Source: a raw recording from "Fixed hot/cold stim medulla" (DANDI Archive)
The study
The authors image live larval zebrafish by two-photon microscopy while the water flowing past them is warmed and cooled, to ask how medulla neurons represent hot and cold. Optical planes are recorded one after another, each during its own run of the same sequence of about 18 min.

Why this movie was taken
It is one plane (index 8) of fish 92, 5 days old, nac -/-; Elavl3-H2B:GCaMP6s, one recording of many and not chosen for what it shows. The calcium indicator is in neuronal nuclei: each small spot is a nucleus, brighter when its neuron is active. The single grey panel is aimed at the medulla but may include neighbouring regions. Clip 0-1068 s, 171 frames, each a 6.3 s average of 15 raw frames, so faster changes are blurred; 0.893 µm per pixel. Smoothed, with fixed contrast; no motion or bleaching correction, so drift and photon noise remain. Approximate temperatures: 24.5 °C at start; cooling to 18.3 by 77 s; about 25 at 100-113 s; 29.9 at 163 s; 27.7 at 193 s; near 31.5 at 219-308 s; 17.7 at 412-497 s; 25 at 540-626 s; 31.8 at 662-733 s; 25.4 falling to 24.2 at 806-867 s; 18.1 at 925-971 s; 28.2 at 1005-1022 s; 24.5 at 1050 s; 28.5 at end.

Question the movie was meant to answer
Does nuclear calcium fluorescence in this plane change with water temperature, and if so, where and when?

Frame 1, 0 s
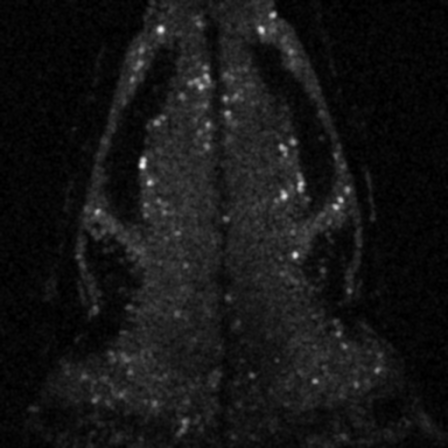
The plane cuts through a 5-day larval hindbrain, aimed at the medulla, with nuclei packed on both sides of a dark midline. The paired nucleus-poor areas flanking this core are probably neuropil, where axons and dendrites synapse, since a histone-tethered indicator leaves fibres dark. The tissue narrows at one end, probably toward the spinal cord, and broadens at the other, but one plane cannot settle its orientation.

In larval zebrafish, trigeminal neurons innervating the head skin carry temperature signals into the hindbrain. Other work finds cells there that follow heating or cooling, either the level or its rate of change, and motor-related cells that shape swimming. When a neuron fires, calcium enters and spreads to its nucleus, where GCaMP6s brightens, then fades over seconds. The water will be cooled and warmed repeatedly, testing which nuclei follow temperature and in which direction.

At about 24.5 °C, before cooling, most neurons show dim signal. A bright minority clusters near the midline in the narrower half, along the neuropil borders and in the thin lateral strips, with fainter scattered nuclei in the broad end. These cells may be spontaneously active or simply carry more indicator. One frame cannot tell, so this is a baseline, not yet a thermal response.

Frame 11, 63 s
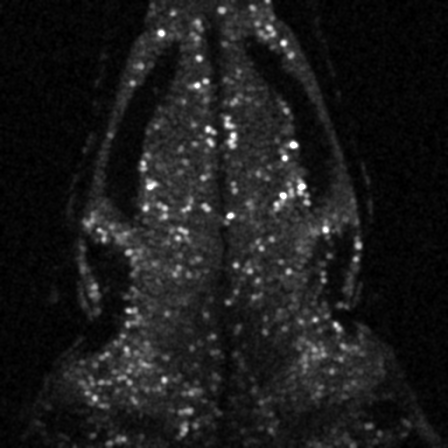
As the water cools toward about 18 °C, hindbrain neurons are recruited progressively, consistent with cold drive spreading from trigeminal afferents into local circuits. Between 19 and 63 s, additional nuclei brighten beside the midline, across the middle of the core and in the broad end. There the outer lobe cells switch sides: one lobe leads until about 31 s, the other from 38 s, before both are active at 63 s. A side-switching motor circuit could do this as readily as temperature. Several cells along the neuropil border stay bright from 13 s onward, so they do not simply follow the deepening cold.

A different event occurs at 6–13 s: neuropil-border clusters on both sides flare together and have largely faded by 19 s. This could be a swim-related burst, a response to cooling onset or a reaction to the start of scanning.

Some nuclei changed between 0 and 13 s, so the first frame is a weaker baseline than I implied. As the water cools, the whole tissue also slides about 2.5 µm along the body axis, so its focus may creep too. The rise picks out particular nuclei while the outline keeps its shape, favouring real activity, but one cooling cannot separate cold from arousal or movement.

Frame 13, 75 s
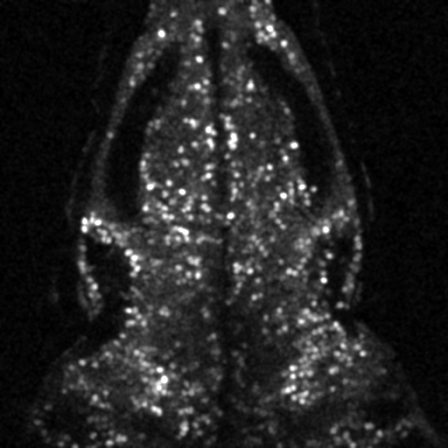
As the water nears its coldest point, about 18 °C, neurons across both halves of the hindbrain are recruited together, much faster than during the earlier gradual rise. By 69 s, clusters along the inner edges of the two lateral lobes at the broad end brighten. By 75 s, many more nuclei have joined through the central core, beside the midline and along the lateral strips, roughly symmetrically.

The tissue outline holds still, and some border nuclei and outer cells of one lobe dim meanwhile, so a focal shift or overall brightening is unlikely to explain the pattern.

This steep step near the end of a long cooling suggests that accumulated cold drive crosses a threshold and engages a wider network, probably including arousal or swim-related cells. A spontaneous swim could look the same. The lobes lead by only one averaged frame, and slow nuclear calcium could create such a lag, so the order does not establish who drives whom.

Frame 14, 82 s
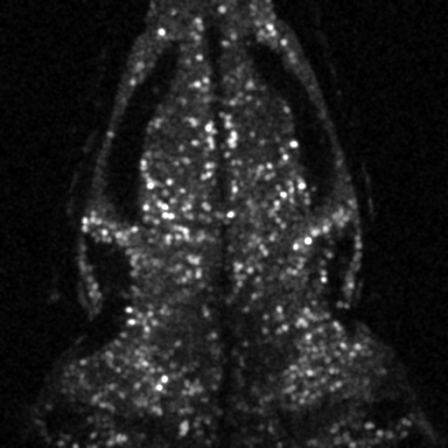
The broad recruitment is already breaking up just as cooling ends and rewarming probably begins. Neurons along the inner edges of both lateral lobes dim sharply, leaving one bright pair on one side, and a row along one neuropil border fades too. Meanwhile, the paired columns beside the midline and many nuclei in the central core stay bright, so activity now differs between populations.

Nuclear GCaMP6s clears over seconds, so this drop suggests that lobe firing largely stopped soon after the peak. That fits cells driven by falling temperature, or a brief swim or arousal burst, and weakens my idea of a cold threshold engaging a sustained network. The persistent cells may follow cold level, or simply hold residual calcium or high baseline signal.

A few nuclei also brighten at the neuropil margins on both sides, close to cells that dim. The tissue shifts slightly, so a small focal change could explain some of these exchanges.

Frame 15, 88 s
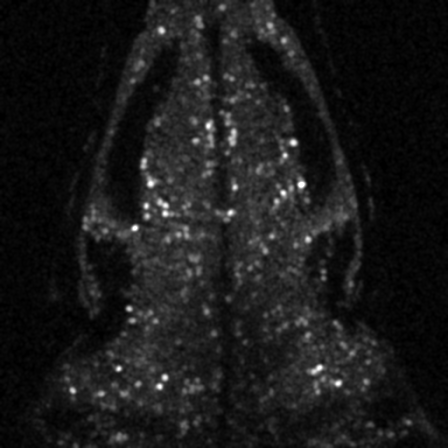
As the water rewarms rapidly from about 18 toward 25 °C, most of the recruited hindbrain network falls quiet. Neurons through the central core dim on both sides, as do those in the lateral bands and much of the broad end. The tissue slides back about 1.4 µm as it warms, so a change of focus probably adds to the loss, but some nuclei stay bright in the same places and it cannot explain it all. Firing has probably stopped or slowed sharply, leaving nuclear calcium to clear. This suits cells driven by cooling or cold level, but also the end of a swim or arousal burst.

Many core cells I listed as persistent at 82 s were therefore probably holding residual calcium. The midline columns and several neuropil-border cells remain bright, the latter more consistent with high baseline signal or ongoing activity than with cold coding.

Against this decline, a few scattered neurons brighten in both lateral lobes, and one at the inner end of a lateral band. They could respond to warming or to release from cold-driven inhibition; the next heating will test them.

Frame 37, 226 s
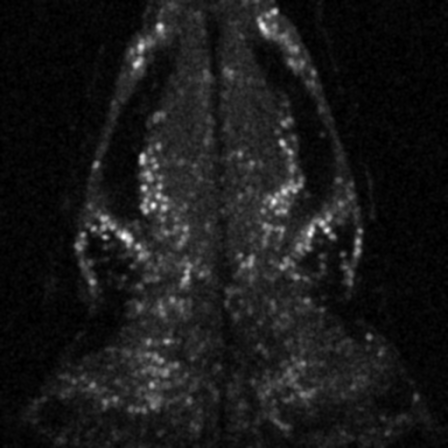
Hot water now engages a dense, two-sided hindbrain network, different from the one seen in the cold. Neurons packed along both neuropil borders brighten abruptly at about 207 s, as the water passes 30 °C on its way above 31, joined by cells in the lateral strips and bands; the midline columns are dim. The first heating, to nearly 30 °C, left the borders quiet although it moved the tissue at least as far, so these rows probably need stronger heat, and a focal shift is a poor explanation for them. The bands change shape and nuclei show in the dark pockets beside them, so focus probably adds contrast there. A swim or arousal burst remains possible. Outer strips in the narrow half and inner-edge lobe clusters had begun to brighten by 182–188 s.

Small medial clusters between bands and lobes behave differently. One side is bright at 119–126 s, the other at 132 and 163 s, then each in turn to 188 s, in episodes of one or a few averaged frames. They resemble turn-biasing circuits of the anterior hindbrain (PMC4841782) more than thermometers. Both borders also flare briefly at 113 s.

The lobe cells I proposed as warming-responsive mostly faded despite continued heating. The midline columns dimmed by 100 s, brightened again as the water slipped from 25 to 23.4 °C, and dimmed with heat, which favours cold drive over residual calcium.

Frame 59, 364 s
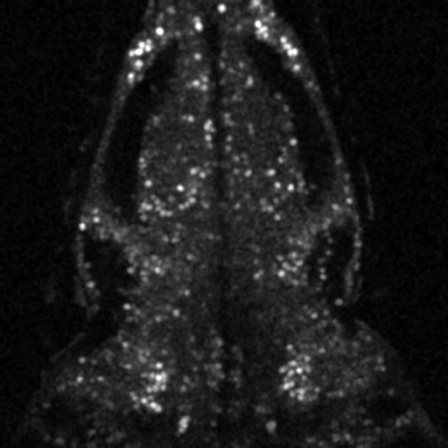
Hindbrain activity switches from a hot-associated to a cooling-associated population. While the water stays near 31.5 °C, neurons along both neuropil borders remain bright, so they probably follow sustained heat rather than a brief swim. They hold until about 333 s, when the water has cooled to about 28 °C, and many are dim by 364 s.

Cells beside the midline and in the core begin to brighten by 339 s, and by 364 s many more have joined on both sides. The midline columns' return supports cold drive. Because the water is only midway down, the recruited cells may sense falling temperature rather than absolute cold.

A third group bridges both phases. The inner-edge lobe clusters and the outer strips of the narrow half, active throughout the hot plateau, do not switch off but grow brighter as the water cools. They may respond to thermal change in either direction, to departure from comfort, or to arousal that outlasts the heat.

The lateral bands had faded by 251 s despite steady heat, so theirs was a transient response or a focal effect rather than a sustained heat signal. Slow drift probably also contributes, as paired large bright bodies appear near the broad-end midline, but it poorly explains border cells dimming while nearby core cells brighten.

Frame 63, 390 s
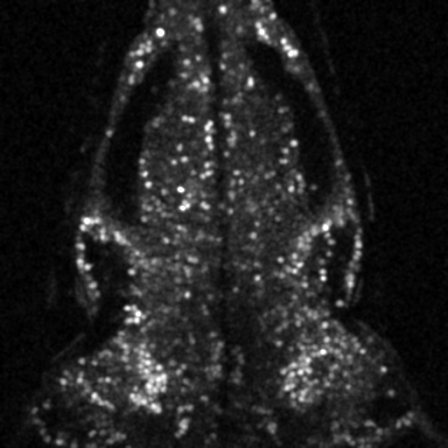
Continued cooling recruits more of the hindbrain network step by step. In the lateral lobes, activity spreads from the inner-edge clusters into many outer cells, strongly by 377 s and on both sides. The lateral bands and adjoining strips brighten over the same period, as does a small cluster between band and lobe on one side, and the midline columns strengthen. Lobes, bands and midline cells were also active in the first cooling, so their return makes a chance swim less likely and favours cold drive, perhaps including cold-evoked arousal.

The bands have now engaged in both heat and cold, so they probably carry arousal, motor or temperature-change signals rather than temperature itself.

Meanwhile, an arc of core cells bright at 364 s, some cells at the bands' inner ends and some outer cells in the narrow half fade. These may respond transiently to the drop, although slight tissue movement around 377 s and slow focal drift could contribute.

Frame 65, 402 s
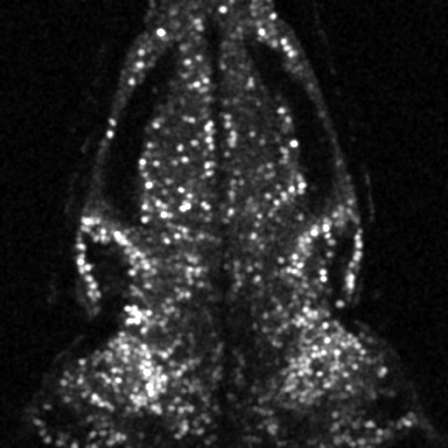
Near the cold extreme, about 18 °C, the hindbrain network widens again on both sides, as it did late in the first cooling. From 396 to 402 s, neurons brighten through the central core, at the inner ends of the lateral bands and across the zone linking core to lobes. Activity also fills more of each lateral lobe, including cells around its previously dim centre. Two recruitments at a similar stage of cooling make strong cold drive, or the arousal or swimming it evokes, more likely than chance.

Cells along both neuropil borders also brighten, including an oblique row running inward from one border. These borders therefore probably mix heat- and cold-responsive neurons rather than forming the mainly heat-driven population I implied; only tracking single cells would show whether some respond to both.

Meanwhile, the paired bodies near the broad-end midline and some outer narrow-half cells dim. Nuclei look crisper and some shapes shift, so a small focal change probably exaggerates the recruitment. The coming cold plateau will test whether it lasts.

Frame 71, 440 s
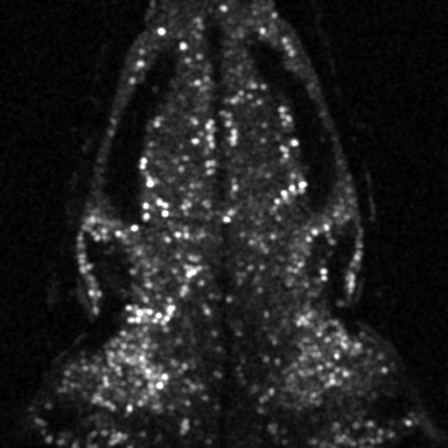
The cold-recruited hindbrain network adapts although the water stays near 18 °C. Activity in the lateral lobes builds to about 415–421 s, then falls through 440 s on both sides, as it does in the inner ends of the lateral bands and many core cells. These neurons probably signal cooling itself, or the arousal it evokes, and their drive weakens once temperature levels off. The similar fade at 82–88 s therefore need not have required rewarming.

The midline columns stay bright, as do several neuropil-border cells and the oblique row. With their dimness in heat, the columns' persistence now favours a sustained cold-level signal over the residual calcium I suggested.

On one side, the cluster between band and lobe gains a row of cells reaching toward the midline, forming from about 402 s and still distinct at 440 s while its surroundings dim; a core group above it is strongest at about 427 s. These could be later-recruited neurons. The tissue slides back by about 1 µm over this period of steady cold, so a small focal shift may have exaggerated some of the dimming.

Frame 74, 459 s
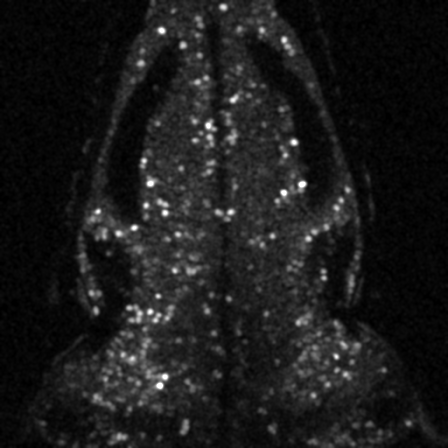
Adaptation to steady cold, near 18 °C, continues through most of the network. Neurons in both lateral lobes dim further, as do the cluster between band and lobe, the row it extended toward the midline, and the core group above it. That recruitment was therefore short-lived, whether it was a delayed response or partly a focal effect. Falling drive, synaptic depression or growing inhibition could each quiet these cells while the water stays cold.

The midline columns weaken on one side but level off on both, still about twice as bright as in heat, so much of their signal does follow the cold itself. The oblique row and its neuropil border lose several active cells, so only some of those may carry a lasting cold signal. A pair at one lobe's inner edge and several border nuclei hold steady, which argues against a general loss of signal.

Beside the midline at band level, a nucleus active since about 396 s is joined by its partner on the other side at 446–459 s, making a bright pair, and a few cells brighten along one outer strip. The partner could be a late cold responder, but slight drift could also reveal it.

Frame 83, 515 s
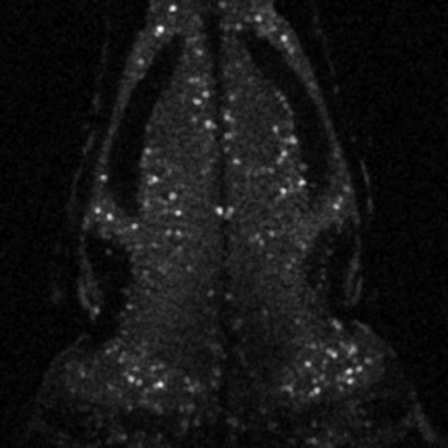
Rewarming ends much of the cold drive that had survived adaptation. From 465 to 496 s, while the water stays near 18 °C, overall activity has levelled off: the cluster between band and lobe and its row fade further, but the midline columns hold and lobe cells take turns, with inner-edge cells brightening slightly on both sides by 496 s. Between 503 and 515 s, as the water leaves the cold, neurons in the lobes, bands and core dim together on both sides. The similar drop at 82–88 s suggests that firing falls when cold is released and nuclear calcium then clears.

The midline pair at band level stays strong through the plateau and weakens by 515 s, supporting a cold response that resists adaptation. The midline columns keep only a few bright cells, as expected if they follow cold level.

One lobe retains several bright outer neurons, but these were already active by 490 s, so warming did not recruit them; the opposite lobe had led at 496 s, and such exchanges between sides suit ongoing motor circuits. The paired bodies near the broad-end midline fade and the tissue slides as it warms, so focal drift probably adds to the losses.

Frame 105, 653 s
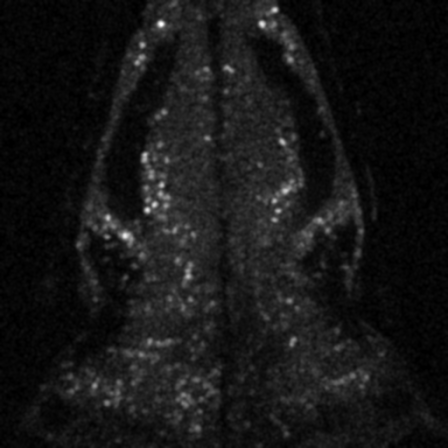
Renewed heating brings back the two-sided neuropil-border network, densest along one border, at 647–653 s as the water passes about 30 °C, near the step seen at 207 s. During the 25 °C hold the borders keep only scattered active cells, apart from two brief flares on both sides at 540 and 603 s, each about one averaged frame long. The second comes with the water steady, so it is more likely a swim or arousal event than a thermal response, and single bright frames need not mark temperature.

The lobes do not fall silent at 25 °C: outer cells stay active in one-sided episodes, one lobe at 571 s and the other from about 577, strongest at 597 s. Their activity is therefore partly independent of cold. Small medial clusters near one lobe brighten similarly at 578 s and about 622 s. The midline columns hold an intermediate brightness until 628 s and dim with heat, consistent with a signal graded inversely with temperature.

By 653 s the bands brighten and change shape, and nuclei appear in the dark pockets, as at 226 s. Heat therefore probably shifts the tissue reproducibly, and repetition alone cannot prove neuronal responses in the bands or broad end.

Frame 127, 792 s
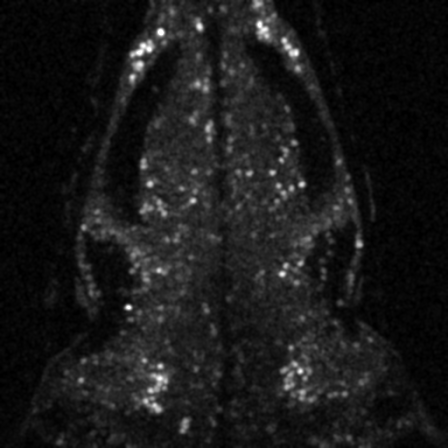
The neuropil-border neurons again hold their activity through sustained heat and let go as it is withdrawn. Both rows stay populated from 653 s through the 31.8 °C plateau and early cooling, then thin to scattered cells by 792 s, when the water is still above 25 °C. Repeating the earlier decline, this strengthens a heat-level signal in many of them. A brief two-sided flare at 703 s rides on top, as at 603 s in cooler water, so swim or arousal activity mixes with it.

The medial clusters between bands and lobes act in episodes rather than following heat. Both sides are bright at 666 s, one at 672–678 s, the other at 691 s, both at 697 s, and both are quiet at 710–722 s before returning at 728–735 s. Swapping sides while the water stays near 32 °C suits a turn-biasing motor circuit better than adaptation to warmth.

As in the first long heat, inner-edge lobe neurons brighten on both sides, by about 685 s, then stay active and grow denser during cooling. Outer-strip neurons in the narrow half also brighten by 678 s and persist, so arousal or temperature change fits these groups better than cold alone. Several cells beside the midline return by 792 s, consistent with cooling. Changing band shapes mean focal drift probably contributes.

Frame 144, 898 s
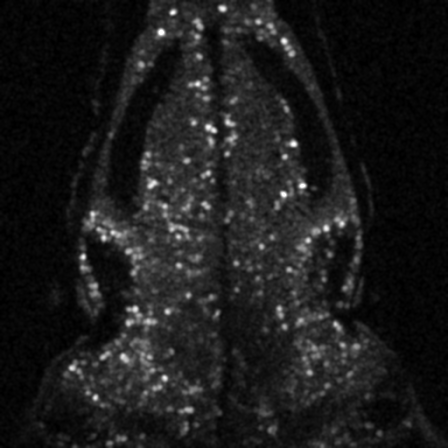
Renewed cooling brings back the wide cold-associated network, the third such recruitment. From 880 to 898 s, as the water falls from about 23 toward 18 °C, neurons brighten on both sides in the lateral bands, their adjoining strips, the core and the lobes, with outer lobe cells clearly stronger on one side. The cluster between band and lobe, already active at 25 °C, again extends a row toward the midline. Recruitment well before the cold extreme favours falling temperature, or the arousal it evokes, as the drive.

The midline columns strengthen earlier, by about 804 s, as the water nears 25 °C, and hold that level through the slow drift to 24 °C before rising again with the cooling. Dim in heat, intermediate here and bright in cold, they fit a signal graded inversely with temperature, with falling temperature adding drive.

During that hold, the narrow-half outer-strip neurons mostly fade, as do the inner-edge lobe clusters, so both probably carried a lingering response to heating or its withdrawal. The later lobe activity includes many outer cells, but nuclear patterns change between 842 and 861 s, so a focal shift may exaggerate this exchange.

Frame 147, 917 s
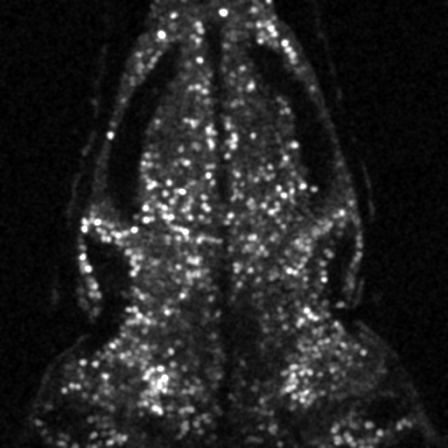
A steep, two-sided recruitment breaks out across the hindbrain as the water nears its third cold extreme, about 18 °C. Little changes from 898 to 905 s. By 911 s the clusters along the inner edges of both lateral lobes have brightened strongly, with many core cells between and just beyond the lateral bands. By 917 s the lobe clusters gain more slowly, while the core keeps filling, more cells join the outer strips of the narrow half, and the row toward the midline is brighter and complete.

The first cooling showed a similar lobe-led step, whereas the second rose more gradually. Cold drive may push the network across a threshold into a burst of arousal or swimming; two such steps make pure chance less likely, but without a record of movement a swim cannot be excluded. I dismissed a threshold too quickly at 82 s; it may gate a transient burst on top of the graded response to cooling.

Outer lobe cells remain stronger on one side, and some on the other dim. One band loses its distinct row of cells, so slight movement or focal drift probably contributes.

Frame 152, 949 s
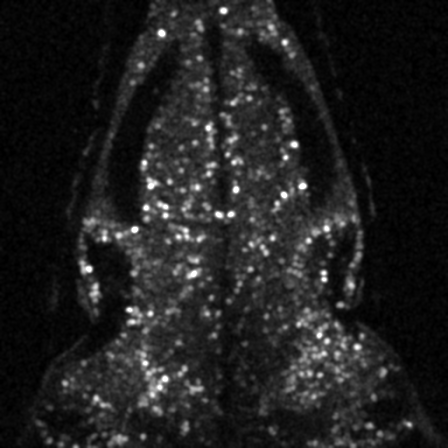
The third cold burst peaks and about half of its extra activity is lost while the water stays near 18 °C, so rewarming is not needed to end it. Core neurons gain until 924–930 s, with more cells joining beside the midline beyond the bands. By 936 s the core, the narrow half's outer strips and the inner-edge lobe clusters have dropped together, and by 949 s the row toward the midline has faded too. Such a shared, quick fall suits a network burst ending as cooling stops, probably through recurrent inhibition or the end of a swim or arousal episode, with nuclear calcium then clearing.

The midline columns and several neuropil-border cells outlast the burst, as does a border column on one side that strengthened by 930 s. One midline nucleus at band level is active from about 904–911 s and its partner joins by 929 s; the pair stays bright as the burst fades, repeating its behaviour on the previous cold plateau.

Outer cells peak later in one lobe, at about 936 s, than in the other, and remain denser there, so activity shifts between sides as it adapts. Slight tissue movement may exaggerate some of these exchanges.

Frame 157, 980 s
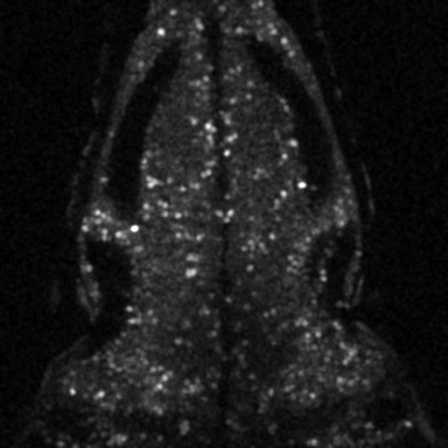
Release from cold now shuts down much of the hindbrain activity that had outlasted the burst. While the water stays near 18 °C, adaptation is slow and patchy: outer neurons thin out in the lobe that had stayed denser, along with core cells near the neuropil borders. The inner-edge lobe clusters do the opposite, brightening again on both sides by 967–974 s, so the cold network is not simply running down; a new arousal episode or the first hint of warming could drive this. Between 974 and 980 s, as rewarming begins, neurons in both lobes, the core and the midline pair at band level dim together. Loss of cold drive at the third rewarming is the likeliest cause, with nuclear calcium clearing afterwards. The pair's persistence on the plateau and fall on warming repeat the previous cycle, strengthening a lasting cold response.

Several midline-column cells, a border nucleus and one at a band's inner end stay bright, so signal is not lost everywhere. The bands had already changed shape by 967 s, with more nuclei at their outer ends, and the tissue slides over 1 µm with the warming, so movement or focal drift probably adds to the losses there.

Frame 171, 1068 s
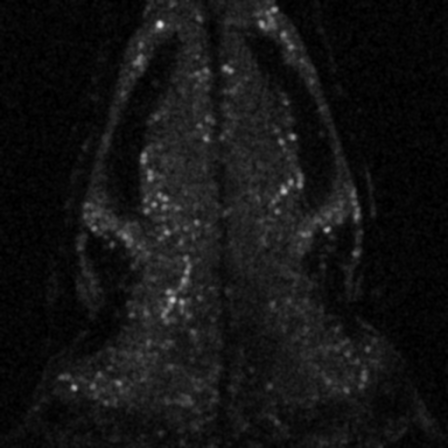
Rewarming silences the remaining cold-associated network, leaving side-switching activity in small medial clusters. By 993 s most core and band neurons have dimmed, while outer lobe cells stay bright longer and shift in brightness separately on each side. At 999 s, in the fastest warming, neurons and tissue along both sides of the narrow half flare for a single averaged frame. This is probably a swim or startle-like burst, although the tissue is also sliding fastest then and the image blurs.

On one side, the short core column and the cluster beyond it brighten at 993–1011 s, peak at 1017–1036 s near 28 °C, and dim by 1055 s. As they dim, the mirror cluster takes over, bright at 1042 s and strong at 1061 s, before activity returns to the first side at 1068 s. The switch suits turn-biasing circuits, whose left-right alternation is faster in warm water (PMC10171858), better than an adapting warming detector; without a tail record this stays a guess.

The neuropil borders keep only scattered cells, about as many as at 25 °C, so 28 °C does not bring back the dense hot rows, matching the first heating. Some midline cells brighten as the water dips to 24.5 °C and fade with warming, fitting a graded inverse signal. The bands change shape again, so temperature-linked focal shifts could mimic part of this.

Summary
In larval zebrafish, skin temperature reaches the hindbrain largely through trigeminal afferents. Here, changing water temperature recruited different nuclear-calcium patterns on both sides.

Cooling engaged the lobes, core, lateral bands and midline columns, at 63–75, 364–421 and 880–930 s. The first and third recruitments ended in a steep step led by inner-edge lobe cells; the second was more gradual. Lobe and core activity faded while the water stayed near 18 °C (421–465 and 930–949 s), and rewarming dimmed much of what remained (503–515 and 974–980 s). These cells probably signal falling temperature, or the arousal or swimming it evokes, more than cold itself. Midline columns were dim in heat, intermediate near 25 °C and bright in cold, including the plateau, fitting a graded inverse signal.

Strong heat, above about 30 °C, engaged dense rows along both neuropil borders, at 207–333 and 647–785 s. Inner-edge lobe clusters and narrow-half outer strips brightened in heat and stayed active well into cooling. Outer lobe cells and small medial clusters fired in one-sided episodes that often swapped sides.

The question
Yes: nuclear fluorescence changes with water temperature in this plane, but the movie answers only partly. Frames at 440 and 898 s show the wide cold-associated network, and 226 s the heat-associated border rows, against sparser activity at 0 s. Cooling recruitment repeated three times, and three other planes of this fish and one plane of another fish also brightened in all three coolings. Sustained border activity came in both strong heatings; heating to 28–30 °C left most border cells quiet.

Opposite changes in neighbouring populations, and fading at steady temperature, argue against a purely optical effect. However, the tissue slides by up to almost 7 µm along the body axis, roughly with temperature, and the bands change shape, so focus shifts could mimic responses, especially there. Indicator brightness can itself depend on temperature. Brief two-sided border flares, including one at a steady 25 °C (603 s), suggest swimming or arousal, which was not recorded, so thermal and motor signals remain mixed.

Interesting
1. The cold response fades without rewarming. At the end of the second plateau almost none of the extra whole-plane signal remained; late in the third, about 40% did, and 62–75% in separate runs of neighbouring planes. Adaptation thus varies between exposures, and a self-limiting arousal or swim episode may set the fast part. I am confident of the fade, but not of its cause. Recording tail movements or motor-nerve activity while varying cooling rate and final temperature would separate these.

2. Medial clusters between bands and lobes swap sides: one at 119–126 s, the other at 132 s; one at 1017–1036 s, the other at 1061 s, then back at 1068 s. They resemble the turn-biasing anterior hindbrain circuit (PMC4841782), whose alternation quickens with warmth (PMC10171858). Confidence is moderate for the swapping and low for identity: the two sides also lit together at 666 and 697 s and were not reliably anticorrelated overall. Faster imaging with tail recording at several fixed temperatures would test it.

3. A midline pair at band level stays bright on both cold plateaus while the burst fades, and dims on rewarming. One member appears during cooling, its partner later (about 446 and 929 s). It may hold a cold-level signal or be released from inhibition. Confidence is low to moderate, because drift could reveal nuclei. Plateaus of different length, with motion-corrected tracking, would test it.

